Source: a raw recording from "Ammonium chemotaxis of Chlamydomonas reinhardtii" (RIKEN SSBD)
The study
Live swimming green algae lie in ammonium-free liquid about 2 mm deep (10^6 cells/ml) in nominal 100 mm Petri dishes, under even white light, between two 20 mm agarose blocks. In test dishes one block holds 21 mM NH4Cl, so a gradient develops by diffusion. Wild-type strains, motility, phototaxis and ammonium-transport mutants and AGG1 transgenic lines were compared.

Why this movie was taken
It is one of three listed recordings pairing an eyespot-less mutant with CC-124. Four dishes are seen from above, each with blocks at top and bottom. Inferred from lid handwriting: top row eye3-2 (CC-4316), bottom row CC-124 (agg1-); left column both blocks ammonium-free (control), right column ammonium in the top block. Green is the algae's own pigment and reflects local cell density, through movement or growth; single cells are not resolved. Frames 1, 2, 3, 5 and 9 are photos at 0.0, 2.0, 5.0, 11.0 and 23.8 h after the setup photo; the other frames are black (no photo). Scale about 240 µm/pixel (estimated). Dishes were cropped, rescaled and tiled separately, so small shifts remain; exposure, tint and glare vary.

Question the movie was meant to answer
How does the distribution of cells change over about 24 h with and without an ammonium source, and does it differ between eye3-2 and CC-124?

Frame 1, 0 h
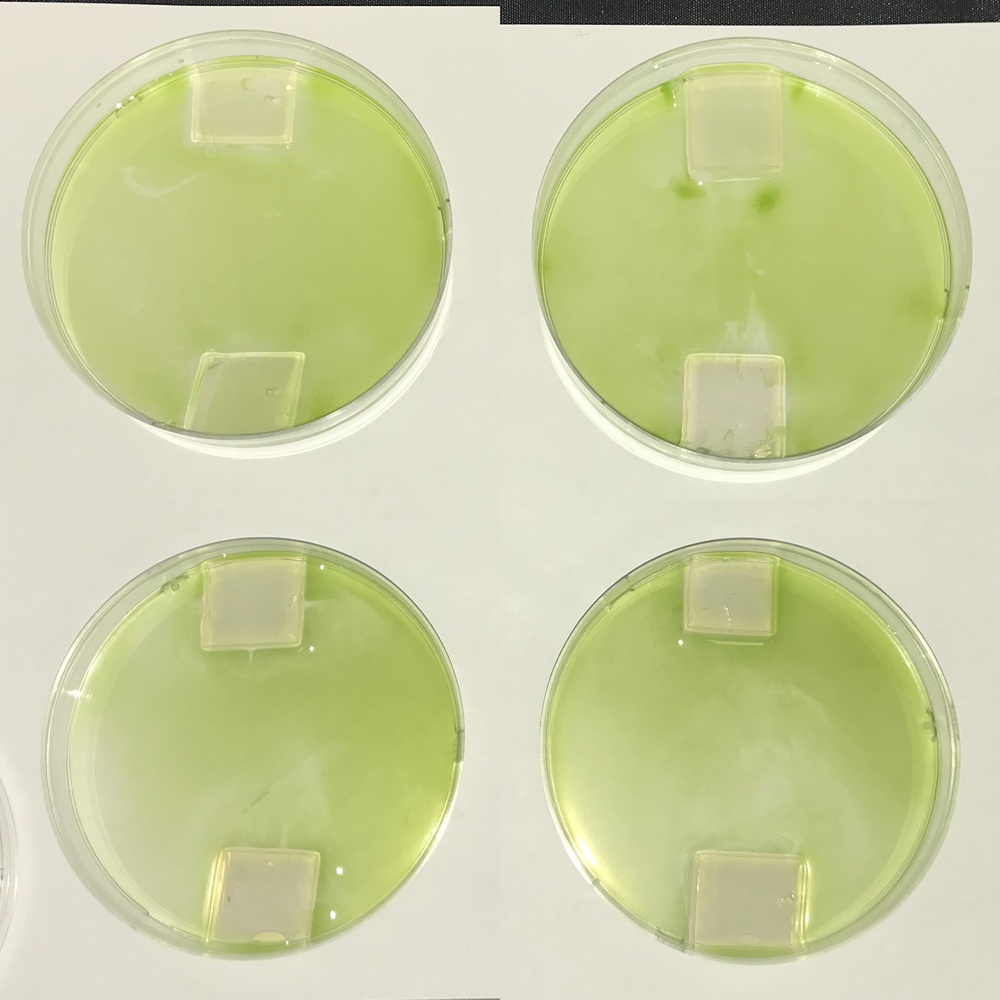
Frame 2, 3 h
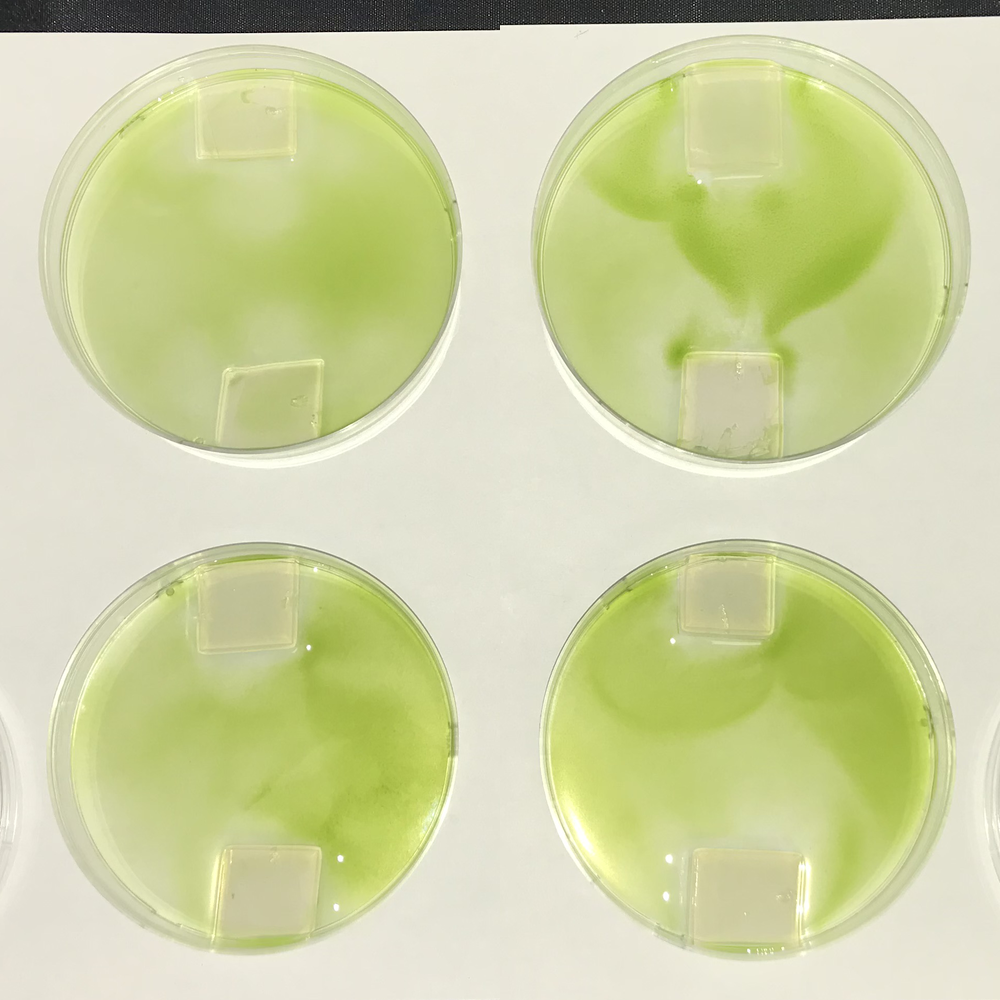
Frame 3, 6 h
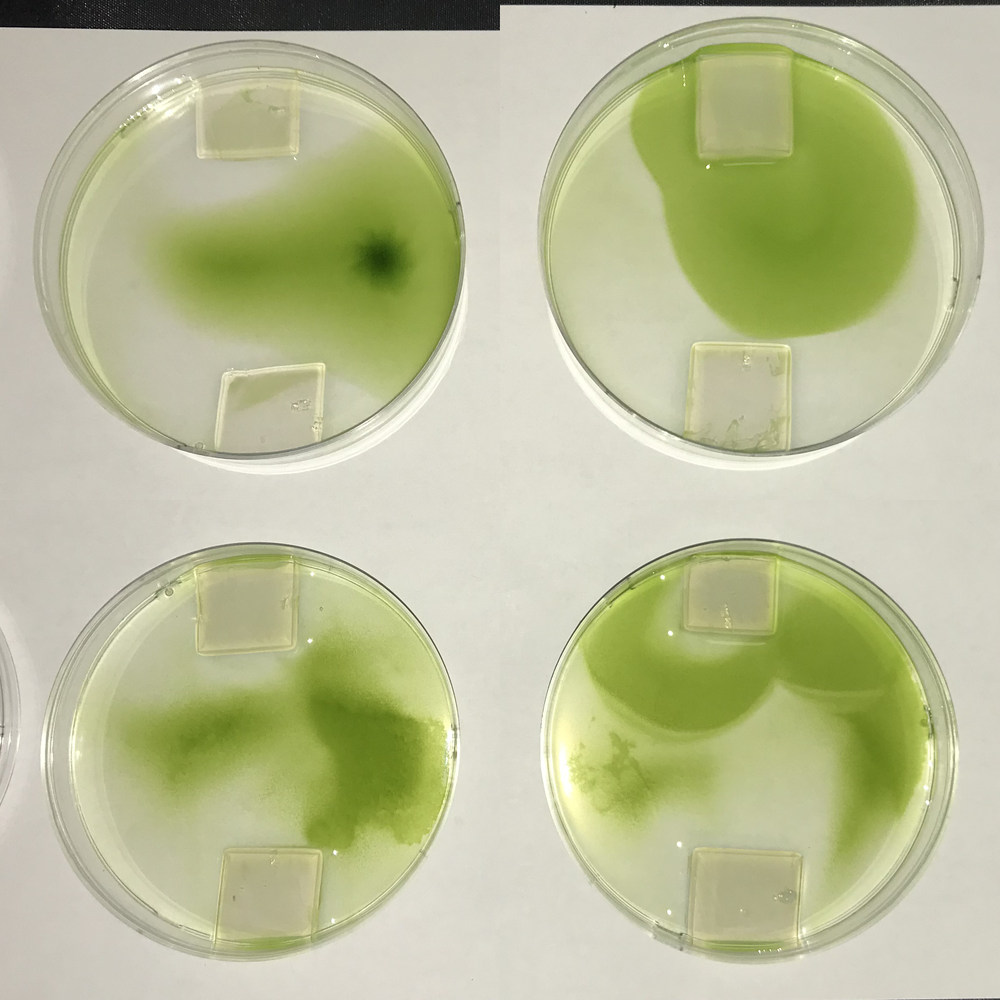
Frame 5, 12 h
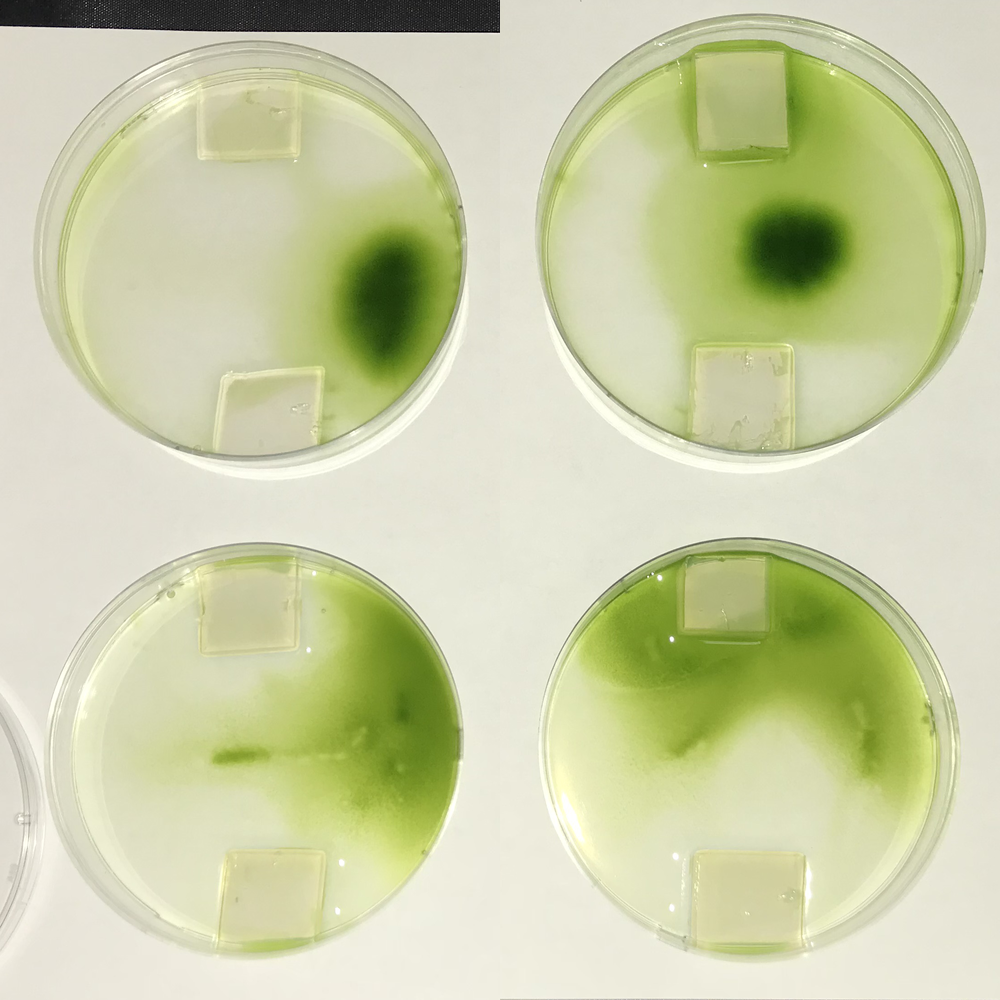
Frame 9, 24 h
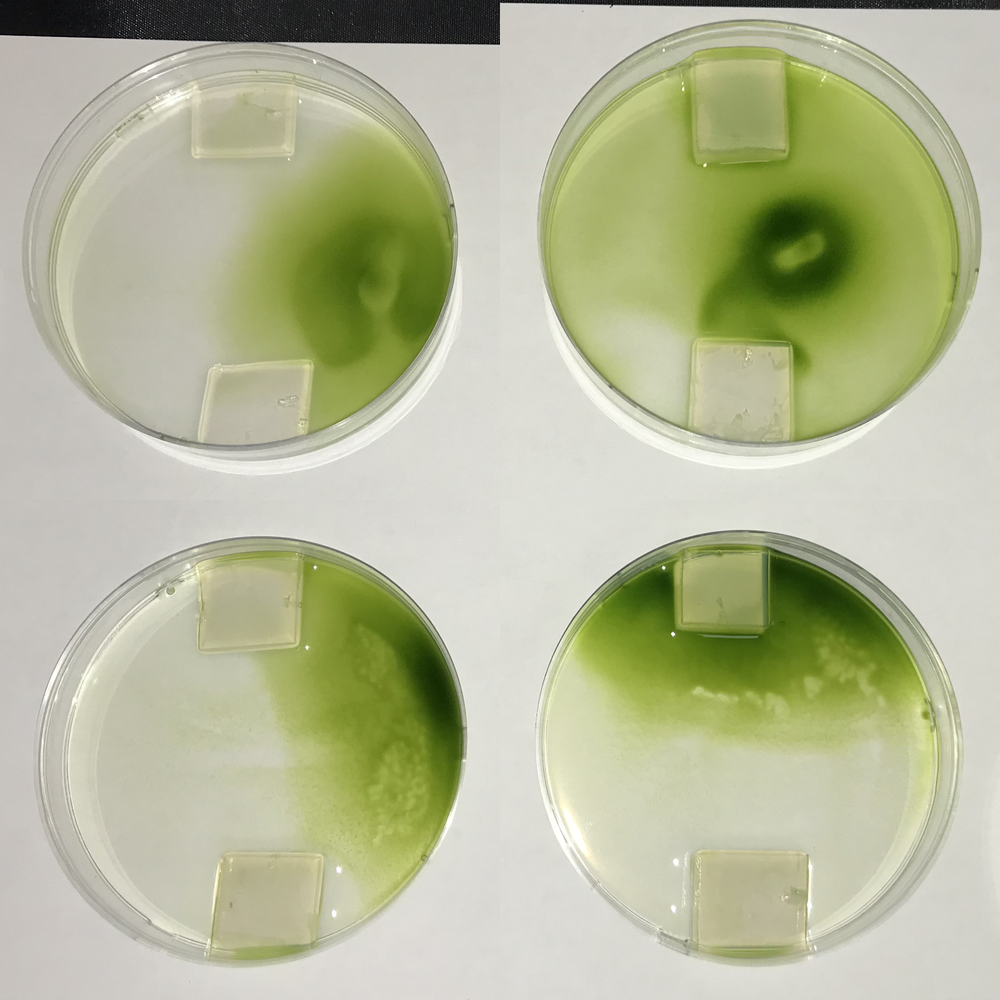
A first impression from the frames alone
Eye3-2 cells fill a sharply bounded domain that is almost uniform inside and not centred on the ammonium block. Frames: by 5 h the cells form one smooth-edged domain of nearly even density, with little rise toward the block. It bulges to the same side on which the control cells gather, and the liquid outside is strongly cleared. Notes: the edge was already about 35 mm out at 2 h, farther than micromolar ammonium should diffuse. Inference: a simple graded response should leave cells densest near the source, whereas a plateau with an abrupt edge suggests a threshold switch, with cells turning or slowing at the boundary and adapting inside. The offset shape suggests that flow stretched the ammonium field. Alternatives are a consumption front made by the cells, or a layer of denser ammonium-laden liquid spreading along the dish floor.

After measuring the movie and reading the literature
Algae fill a sharp-edged patch around ammonium
About five hours after an ammonium-soaked block is added, eyespot-less swimming algae in two of two dishes pack into one smooth, sharp-edged patch; its edge had earlier lain further out than diffusion alone should carry ammonium, so liquid flow probably helped set its outline.

Chlamydomonas is attracted to ammonium. In a simple gradient one expects a graded crowd, densest at the source. Near 5 h, eye3-2 instead forms one smooth domain, about twice the starting density inside and a quarter to a third of it outside. Its edge is about 2.5 mm wide in 2 of 2 ammonium dishes photographed then, against about 13 mm in their two controls. Cause was not tested: nobody measured ammonium, flow or single cells here.

Three parts of the finding need correction. The even interior is not distinctive: variation inside is 11% and 7%, but 19% and 11% in controls, and in the main dish density rises away from the block towards the site of the 11 h blob. At 2 h there is no plateau but lobes with a dense inner rim, clearly sharper than control in 2 of 3 movies. And the sideways bulge does not repeat: +10.1 mm here, -0.9 mm in 8_24. CC-124 shows smaller lobes, clearly sharper than control in 2 of 3 early photos and 1 of 2 at 5 h, so a mutant-only effect is not supported.

The early reach is notable. Diffusion would put 1 uM ammonium at about 21 mm at 2.0 h and 26 mm at 2.9 h; edges lie beyond on 10 of 11 and 11 of 11 bearings. At 5 h this holds on only 7 and 5 of 11. The source paper's dye crossed half the dish in 3 h with a fitted diffusion coefficient some 32 times the published one. The authors blame image analysis; convection fits as well. I infer that flow, from dense ammonium liquid or setup stirring, laid out much of the ammonium early. Against a simple version, the main front kept advancing (median 6.7 mm) while 8_24 did not.

Sharpness remains a puzzle. Passive mixing over two hours would blur a step to roughly 14 mm (arithmetic), so cells are being held. A threshold turn is possible; so is inward flow driven by cell weight, though control crowds stay diffuse. Slowing is disfavoured: uniform ammonium changed no motility measure in CC-125.

The nearest paper, PMC10319813, reports positive eye3-2 chemotaxis and cites Supplementary Fig. S7, which I could not view. Its text describes no bounded domain; seven further searches found none. Decisive tests: ammonium with dye, salt-only blocks, paralysed cells, tracking across the edge. This assay's gradient should not be assumed diffusive.

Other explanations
1. Threshold switch at the edge with adaptation inside (first reader), about 0.2. For: edge 5 times sharper than in controls in 2 of 2 dishes, inner rim at 2 h. Against: a flow-made steep ammonium edge needs no threshold; the even interior is not distinctive (control CV 0.107); main's interior is condensing. The slowing version is disfavoured: uniform ammonium changed no motility measure in CC-125, while waveform switching was lower up-gradient (PMC11621555; other strain and geometry). Untested here: turning at the edge.
2. Inward flow driven by cell weight sharpens the edge (bioconvection), about 0.3 as a contributor, not exclusive. For: ammonium-free dishes also gather into bodies with cleared surroundings, and dense C. reinhardtii regions drive rolls (PMC13014229). Against: those control bodies have edges about 13 mm wide (slope/step 0.070, 0.080), so cell weight alone does not suffice.
3. Dense ammonium liquid spreading along the floor: preferred form of the main explanation. 21 mM NH4Cl is about 0.03% denser than water (established knowledge plus arithmetic). Stirring at setup or tilt is equally open.
4. Ammonium consumption front, about 0.07. amt4- cells still respond, though other transporters remain.
5. Phototaxis or uneven light, about 0.05 for the edge: strain lacks the eyespot, controls have no such edge. A light or tilt bias may explain the later rightward drift.
6. Imaging artefact, under 0.02. The view projects about 2 mm of depth, so a floor layer and a full-depth step look alike; projection would blur rather than sharpen. Tiling and rescaling were per dish, so they could shift front positions by a few pixels, not create one dish's edge. No averaging. Sparse photos hide how the edge formed.

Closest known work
Nearest: PMC10319813 (opened; source). Same: assay, strain, density maximum away from the block before arrival. Differs: no sharp-edged domain described; ascribed to cell cohesion; convection assumed zero. Left as new: the sharp edge itself (2 of 2 eye3-2 dishes near 5 h) and its early reach beyond diffusion.
PMC11621555 (opened in part). Same: ammonium chemotaxis. Differs: lanes and chambers described as flow-free, CC-125 accumulating at the source; biased turning, no kinesis. No bounded domain in the passages read.
PMC13014229 (opened in part). Same: dense C. reinhardtii regions drive convection rolls and fronts. Differs: 9 mm chamber, 30 times the cell density, blue-light driven, the front is of beads.
PMC11082159 (not opened; abstract). Same idea: buoyant flow disturbs solute fronts. Differs: no cells.

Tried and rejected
Local edge width as discriminator: rejected, controls similar; replaced by slope/step along the whole outline. Interior evenness as the special feature: rejected, the 8_24 control is as even as main's ammonium dish. Rightward bulge as a rule: rejected, 8_24 is centred at 5 h. Early arrest of the front as a rule: rejected, main advances on 10 of 11 bearings. Blue clipping as cause of flatness: rejected. Specific to the eyespot mutant: not supported, CC-124 shows smaller lobes, though less sharp and not in every photo. At 2.9 h in 8_24 neither steepness measure separates eye3-2 ammonium from control. Search for a sharp-bordered chemical trap in ciliates: no direct match.

